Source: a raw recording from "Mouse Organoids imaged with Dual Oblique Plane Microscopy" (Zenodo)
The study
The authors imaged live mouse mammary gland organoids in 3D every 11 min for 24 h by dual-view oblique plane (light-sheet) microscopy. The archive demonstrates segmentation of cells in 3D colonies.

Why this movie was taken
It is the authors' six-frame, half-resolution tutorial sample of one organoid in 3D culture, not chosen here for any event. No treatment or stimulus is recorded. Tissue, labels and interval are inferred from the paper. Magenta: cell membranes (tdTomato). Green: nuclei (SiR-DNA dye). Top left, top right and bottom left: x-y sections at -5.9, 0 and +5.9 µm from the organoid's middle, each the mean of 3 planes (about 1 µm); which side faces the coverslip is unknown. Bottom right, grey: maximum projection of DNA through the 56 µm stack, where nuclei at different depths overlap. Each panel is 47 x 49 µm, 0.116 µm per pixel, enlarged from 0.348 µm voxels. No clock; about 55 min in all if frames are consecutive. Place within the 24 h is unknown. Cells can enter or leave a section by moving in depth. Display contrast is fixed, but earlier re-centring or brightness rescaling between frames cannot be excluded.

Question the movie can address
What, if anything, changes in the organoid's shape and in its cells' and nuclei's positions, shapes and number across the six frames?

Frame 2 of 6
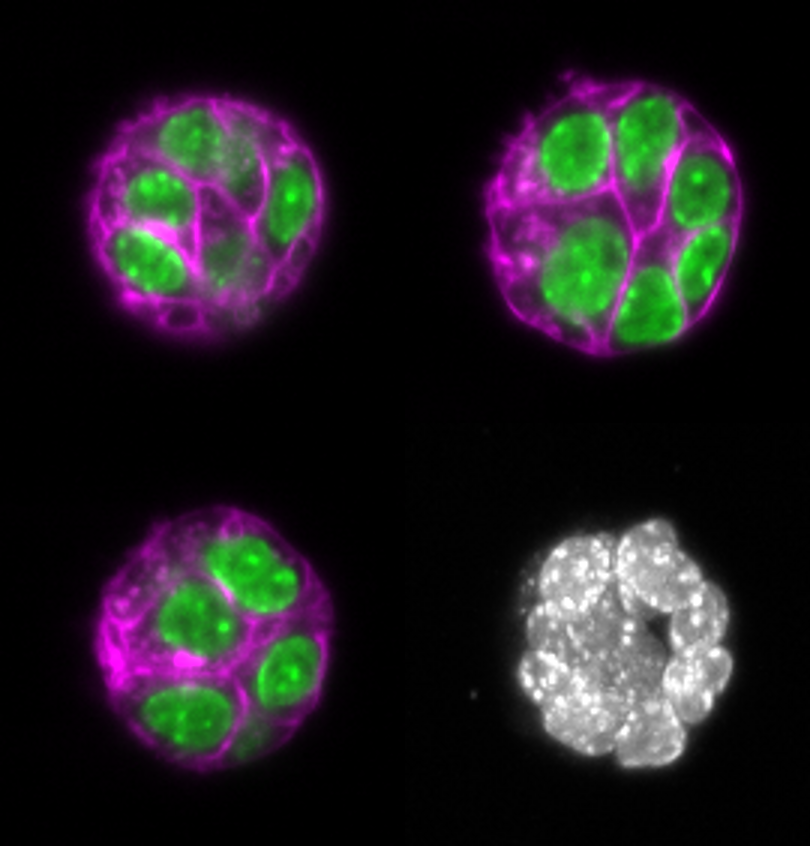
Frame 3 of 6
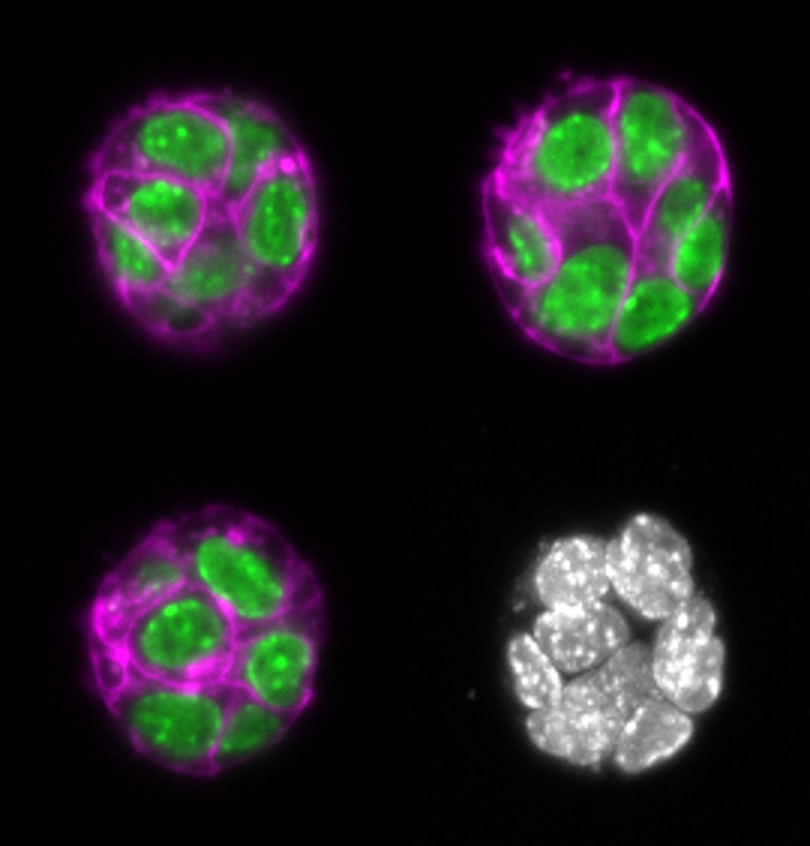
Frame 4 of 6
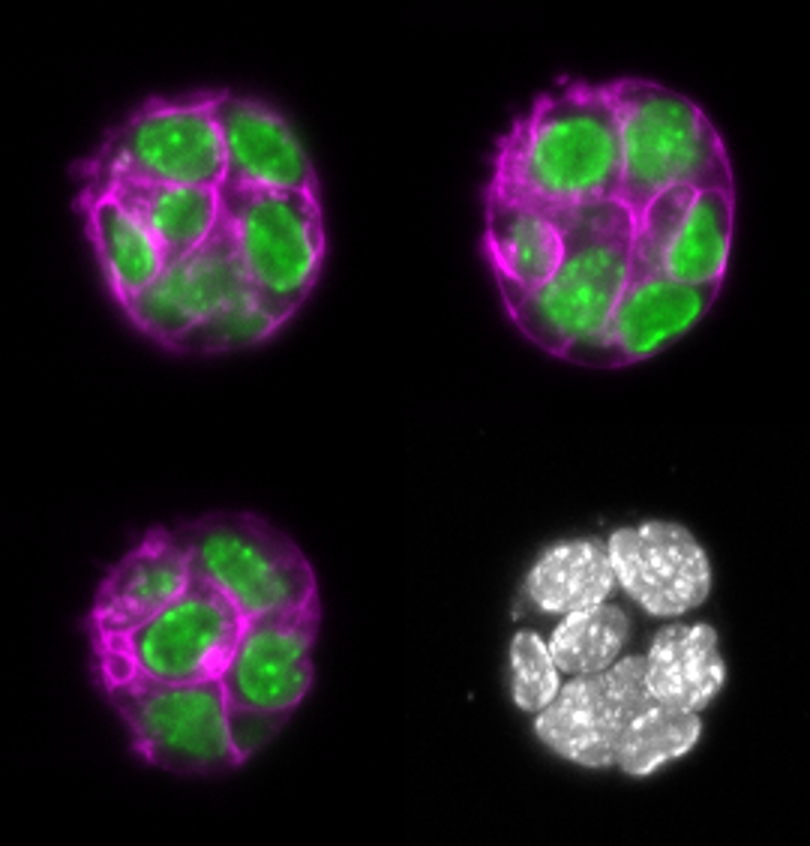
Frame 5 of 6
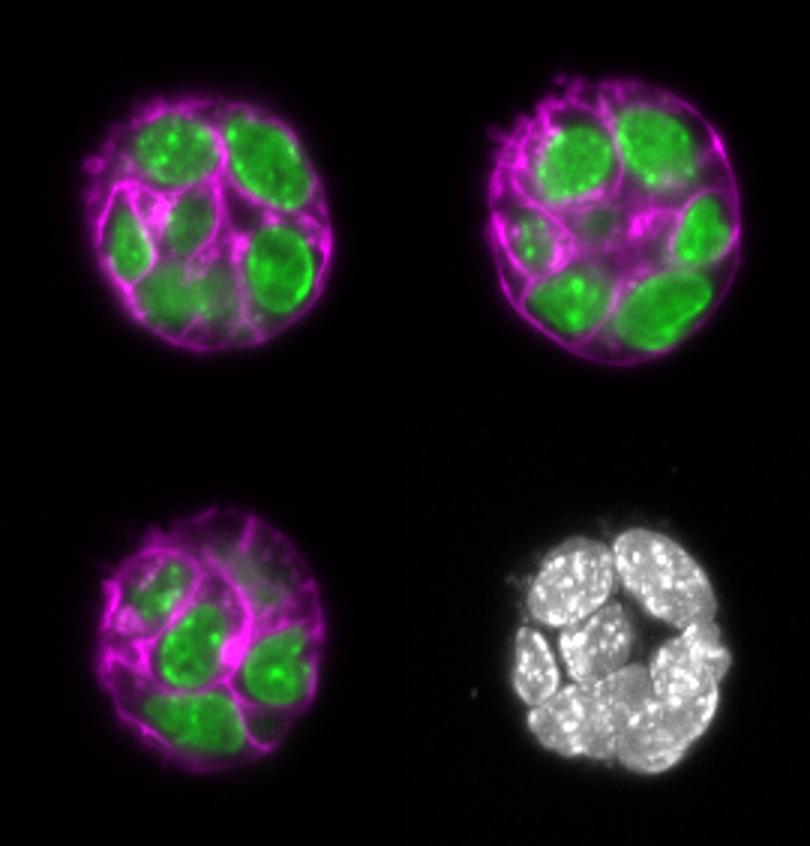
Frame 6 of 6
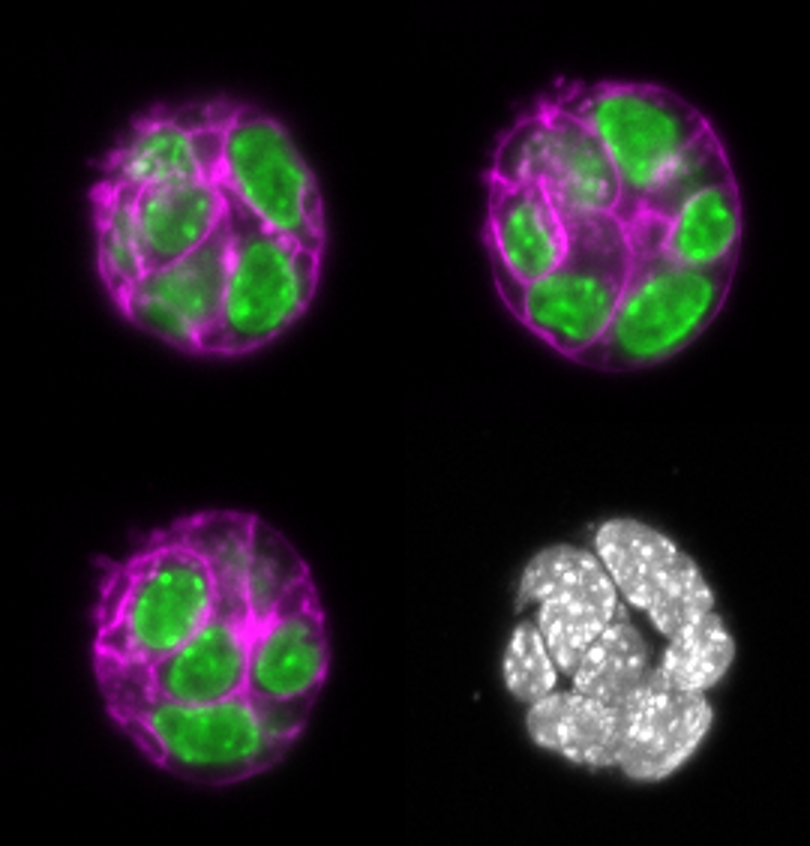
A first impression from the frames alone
One nucleus turns about 95° while staying in place, as its neighbours shift past it. Seen: the chromocentre pattern turns 20-30° anticlockwise in every interval from frame 2, and the notch turns with it from frame 4. The section as a whole swings only a few degrees. Upper-flank nuclei cross several µm in depth, yet this nucleus stays in its section. Known: nuclei can spin in motile cells through dynein or actomyosin. Inference: the cell may act like a roller, turned by shear between neighbours sliding in different directions, or the nucleus may spin inside a stationary cell. A local rotation axis passing through this cell would also make it turn in place.

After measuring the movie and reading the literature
A nucleus turns about 87° in a crowded organoid
In one optical section of a live mouse organoid, one cell's nucleus appeared to turn steadily by about 87 degrees while staying almost in place, far more than its neighbours turned around it, but three sections cannot show whether the whole cell turned too.

What cannot be tested comes first. Three planes do not give a 3D rotation axis, the membrane has no marks that would show the cell itself turning, and there is no second movie or drug treatment.

One nucleus, on the right flank at +5.9 µm, shows a sustained turn. It is the only one of 15 section-tracks to turn the same way by at least 18 degrees in four intervals running. Its bright central spot, satellites and notch turn 24, 24, 21 and 18 degrees anticlockwise from frame 2, 87 in all, after none in the first interval. Excluding the rim again gives 87. Its matches (0.67-0.76) exceed every wrong-nucleus match under an equal search (maximum 0.53, n = 37). Imposed turns were recovered, and derotated images line up.

Some measurements go against a simple spin. In the z = 0 section, what is probably the same nucleus turns the same way, but by only 48-54 degrees, and almost pauses in frames 4-5. A direct match of frames 3 and 6 fails. The outline's long axis stops turning after frame 4. Tilt or deformation therefore probably contributes. Other nuclei turn too, in either direction; one turns 45 degrees in a single interval.

The surroundings turn less. The section turns 9-12 degrees. The bearings of two neighbours change by 28 and 18 degrees; a third moves 5 degrees the other way over frames 2-4. The membrane around the nucleus shows no consistent turn.

Could the processing have made it? Averaging three planes or a fixed contrast cannot rotate one nucleus alone. Re-centring shifts everything together. Sectioning can: a nucleus that tilts presents new cuts, and this remains the main caution. Six frames may also have caught a brief event, so no frequency can be given.

The cause is untested. Shear from neighbours could roll the whole cell, or motors could turn the nucleus inside it. A still outline does not decide, because neighbours shape it. The full stack, a cortical or centrosome marker, and inhibition of myosin or dynein would.

The source paper describes moving nuclei and rotating organoids, but no turning of individual nuclei in the passages read. The nearest paper opened, PMC12387757, shows nuclei of isolated Caco-2 cells rotating at about 50 degrees per hour through actomyosin. What is left is one measured example in a packed mammary organoid, at about 119 degrees per hour if frames are 11 minutes apart.

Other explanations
1. Whole-colony rotation. Against: section turn 9-12°; nuclei turn in both directions; pooled rigid fit R² 0.08. For: the paper's videos follow solid rotation of organoids, and single-interval fits give up to 14° out of plane, R² 0.13-0.73, so the fit is too noisy to exclude some. Main cause 0.05.
2. Successive cuts of a tilting nucleus. For: spots fade, cut area changes, frame 3-6 fails, z = 0 disagrees in frames 4-5. Against: the same spots and notch turn for four intervals, and z = 0 turns in the same sense. Main cause 0.1; contributor 0.7.
3. Deformation, the notch moving or deepening. Against: interior-only angles agree. For: notch deepens from frame 4. Main cause 0.03.
4. Rolling driven by shear between neighbours. For: two of three followed neighbours orbit in the same sense. Against: they move much less than the nucleus, and the upper one moves slightly the other way over frames 2-4. Forces and slip unmeasured. 0.35.
5. Dynein- or actomyosin-driven turning of the nucleus. Known in other cells, untested here. 0.35.

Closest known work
Nearest opened: PMC12387757 (passages). Nuclei of singly isolated Caco-2 epithelial cells rotate clockwise at about 50°/h through actomyosin, with cytoplasm circulating. Same: sustained one-way turning of an epithelial nucleus, tracked by texture. Different: isolated cells on glass, always one direction, slower than about 119°/h here (if frames are 11 min apart, inferred). It cites Chin et al. 2018: single MDCK cells in 3D culture whose nuclei and whole cells rotate either way (not opened, second-hand).
PMC6237597 (opened in passages): mentions rotational motion of nuclei in confluent Caco-2 epithelium, little quantified in the passages read. Different: flat monolayer.
PMC10183373 (opened): source paper; organoid rotation only.
PMC4686989 (abstract only): model of coherent rotation of confined epithelial sheets.
Left as new: one measured example among neighbours in a multicellular mammary organoid. My search was limited to open papers.

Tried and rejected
- Fixed-threshold segmentation merged nuclei and mis-centred crops; replaced.
- Nuclear long axis: -37, -21, -14, -18, -19. It follows the turn only to frame 4 and then stops, unlike the texture; the notch and changing cut may explain this, but it counts as a measure that does not show the later turn.
- Polar shift gave +60 for frames 5-6 on the inner ring and +22 on the wider ring; the former treated as a mismatch.
- Direct frame 3-6 match failed.
- Watershed cell outlines too ragged to measure cell rotation.
- Rigid fit to nuclear displacements explains little and is noisy.
- My first count of a 72° turn for the mid-left nucleus is cut to the 45° step: the next step is indeterminate.
- Upper-flank depth movement was not measured.
- A last literature search was refused.

